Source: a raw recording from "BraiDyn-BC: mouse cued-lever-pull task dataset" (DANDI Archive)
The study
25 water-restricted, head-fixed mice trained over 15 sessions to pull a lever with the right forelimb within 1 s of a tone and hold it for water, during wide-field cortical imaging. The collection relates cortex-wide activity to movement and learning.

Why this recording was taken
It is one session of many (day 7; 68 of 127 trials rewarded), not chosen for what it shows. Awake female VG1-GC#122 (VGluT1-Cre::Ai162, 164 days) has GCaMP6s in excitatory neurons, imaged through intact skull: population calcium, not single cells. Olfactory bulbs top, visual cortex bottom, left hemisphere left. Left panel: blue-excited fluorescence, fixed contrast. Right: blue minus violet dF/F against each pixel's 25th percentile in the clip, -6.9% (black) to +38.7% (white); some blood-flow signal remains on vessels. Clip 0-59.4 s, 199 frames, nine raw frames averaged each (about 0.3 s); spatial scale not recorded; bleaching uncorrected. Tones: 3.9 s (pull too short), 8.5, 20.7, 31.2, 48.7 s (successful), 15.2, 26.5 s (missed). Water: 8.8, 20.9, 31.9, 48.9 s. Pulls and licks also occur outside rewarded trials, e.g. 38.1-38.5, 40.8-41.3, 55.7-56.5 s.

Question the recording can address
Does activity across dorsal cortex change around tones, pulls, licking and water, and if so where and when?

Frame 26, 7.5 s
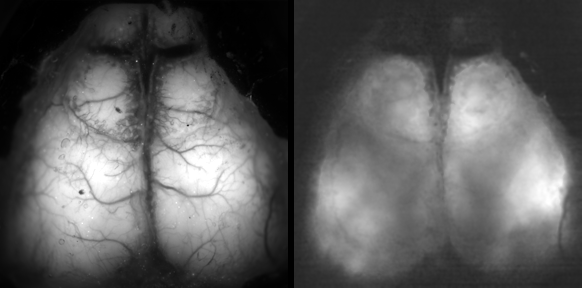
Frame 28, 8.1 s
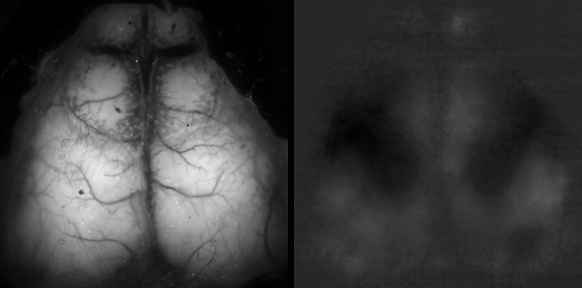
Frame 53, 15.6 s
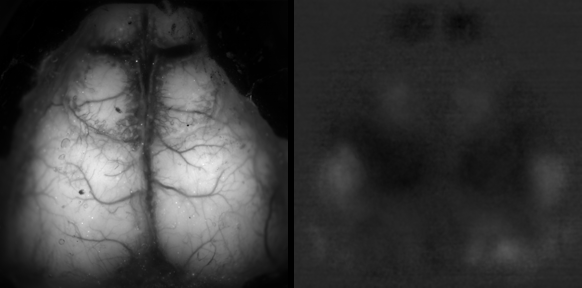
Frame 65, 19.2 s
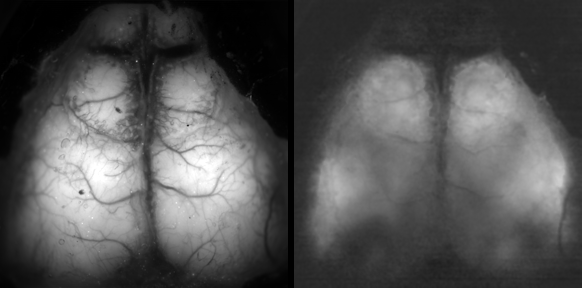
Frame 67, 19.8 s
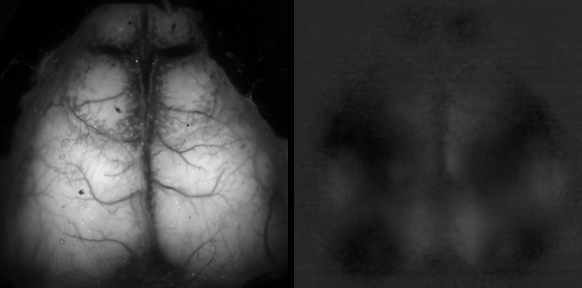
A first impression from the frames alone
Frontal-barrel state returns about 2-3 s after each movement bout ends. The notes call these bursts spontaneous events of quiet spells, but the listed times suggest they are locked to the end of movement. Last pull or lick to burst: 5.2 to 7.5 s, 16.9 to 19.2 s, 27.7 to 29.4 s, 45.2 to 47.1 s (wider pattern) and 56.5 to 59.1 s, or about 1.7-2.6 s. Weaker versions fit too: 12.7 to 15.0-15.6 s, 23.8 to 26.1-26.4 s, 41.3 to 43.5 s, and 52.2 to 54.3-55.2 s. A movement-offset rebound, or a return to whisking or an idle state after limb drive stops, would explain the regular order better than random arousal. The latency is only inferred from few events, and intervals between bouts are short, so some regularity is expected by chance.

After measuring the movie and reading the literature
Bursts rarely follow movement immediately in one mouse
In three one-minute clips from one mouse, only 2 of 17 sudden bright bursts across frontal and whisker cortex that fell in quiet gaps came within 1.4 seconds after pulling or licking stopped, and the rest showed no fixed 2-3 second delay; three other mice did not show this pause.

Adverse results first. The early silence described below is absent in all three other mice opened (8 rises early against 5 late, as exposure predicts). Its 1.4 s limit was chosen from the data. Cause cannot be tested here, because there is no face video and frames are 0.3 s.

Mouse VG1-GC#122 shows abrupt bilateral bursts, strongest in medial frontal and barrel cortex. They appear in uncorrected blue light and the image does not move.

The first reader noticed that the last pull or lick precedes bursts by about 2 s. The strong listed times are correct, but three of eight bursts were left out, including the largest at 20.4 s. Most 'weaker versions' are 1-2% ripples in frontal cortex, and 7 of 12 bouts have no burst 1.4-2.7 s after they end.

Is burst timing locked to the end of movement? In the main clip the spread is a little smaller than random placement in the same gaps (0.56 against 0.94 s, p = 0.037). Across three clips of this mouse it is not (0.87 against 0.96 s, p = 0.23), and clip o4 shows nothing (p = 0.89).

What remains is an early silence: 2 of 17 quiet-gap bursts fall within 1.4 s of a bout's end, against 7.6 expected from shifted times (p = 0.005). By clip it is 0 of 7, 2 of 5 and 0 of 5, and other cuts give p between 0.02 and 0.12. It is not merely a pause after a previous burst (2 of 136 frames against 13 of 116), and the detector finds 36 of 41 bursts inserted there. Afterwards the rate is roughly flat, about 0.3 per second, with no further locking (p = 0.29). Gaps never exceed 3.9 s, so early silence and the next bout leave a window of about 1.4-3.9 s. A 2-3 s delay then looks regular without a clock.

Some bursts do belong to movement: 12 of 24 lie within 0.45 s of a pull start (5.7 expected, p = 0.005), 6 of 24 fall inside bouts, and in other mice 9 of 10 sharp events sit at pull starts. Yet in late quiet time the rate is the same near and far from the next bout.

The rebound interpretation is not supported. Release from a quiet period of uncertain cause fits better and is close to PMC10592480, where frontal variance falls around locomotion and recovers after it; PMC10120783 reports raised M2 after spontaneous stops. The source text read aligns only to pull onset. The claim covers one mouse, three minutes and 24 bursts.

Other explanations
1. Offset-locked rebound, the reader's reading (about 10%). For: main SD p = 0.037; o6 window p = 0.015. Against: pooled spread p = 0.23, o4 p = 0.89, no burst in 26 of 42 gaps, no residual locking (p = 0.29).
2. Bursts belong to a pull, or are twitches that move the lever (about 20%). For: 12 of 24 lie within 0.45 s of a pull start (5.7 expected, p = 0.005); to-onset spread 0.63 s against 0.97 (p = 0.01); in other mice 9 of 10 sharp events lie within 0.35 s of a pull start, and the tenth is inside a lick bout. Against: rate in late quiet time does not depend on nearness of the next bout; main has only 2 of 8 at a pull start (p = 0.48).
3. Unrecorded whisking or whole-body twitches (about 10%). Fits barrel + frontal pattern; untested, since there is no face video and load comes only as 2 s means.
4. Epileptiform flashes of the indicator line (about 5%). Sudden, large and frequent, but patterns vary and can include visual cortex; the authors report none; 0.3 s frames prevent a width test.
5. Chance or choice of cut, no true silence (about 5%).
Artefact of motion, blood flow or display: unlikely. The 'frontal-barrel state' seen as contrast against dark limb cortex is partly limb decline: contrast rises after offset in 5 of 6 movies while frontal + barrel is significantly raised in 0 of 6.

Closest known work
Nearest: PMC10592480 (passages opened). Wide-field imaging of head-fixed mice on a wheel: anterior lateral frontal variance is high at rest, begins to fall more than 2 s before locomotion, is low during it and rises again after offset; averages hide it. Same idea of fewer frontal fluctuations around movement. Left as new: discrete frontal-barrel bursts around lever and lick bouts with an early silence of about 1.4 s, in one mouse.
PMC10120783 (passages opened): in the 3 s after spontaneous locomotion stops, anterior M2 activation rises and M1/M2 connectivity exceeds rest. It is a window mean, without discrete bursts or latency.
PMC9671502 (passages opened): self-initiated lever pulls with 3 s lockout; repeated recent pulls likely enforce oscillations in cortical traces. Same caution; differs in aim (decoding before pulls).
PMC5604087 (passages opened): epileptiform flashes in some GCaMP6 lines; Slc17a7-Cre;Ai95 had none; Ai162 not seen in the passages read.
PMC13326863 (passages opened): brief whisking with body twitches and pupil dilation, and auditory-cortex modulation; not offset timing.
PMC6331430 (search abstract only): large slow fluctuations in quiet wakefulness.

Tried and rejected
Circular shifts of latency spread: significant in main and o6, but they mainly register that few bursts fall in or just after bouts, so placement within gaps replaced them. Offset-triggered averages: peaks near 2-3 s barely leave the chance band. Contrast index: driven by limb decline. Onset locking: p = 0.01, but rate is unaffected by nearness of the next bout. Generalising the early silence to other mice: failed. ROIs were placed by eye from variance maps. Our earlier wording that movement suppresses bursts is dropped: 6 of 24 fall inside bouts.
Projection, averaging, excerpting: 0.3 s averaging blurs latency by about 0.15 s and hides burst width but cannot make a 1.4 s silence. The 25th-percentile baseline is a fixed rescaling per pixel and does not move burst times. Slow GCaMP6s decay after a bout could mask small bursts; the insertion test misses 5 of 41. Excerpting one minute per session, with gaps never above 3.9 s, can produce the 2-3 s regularity and limits all counts.

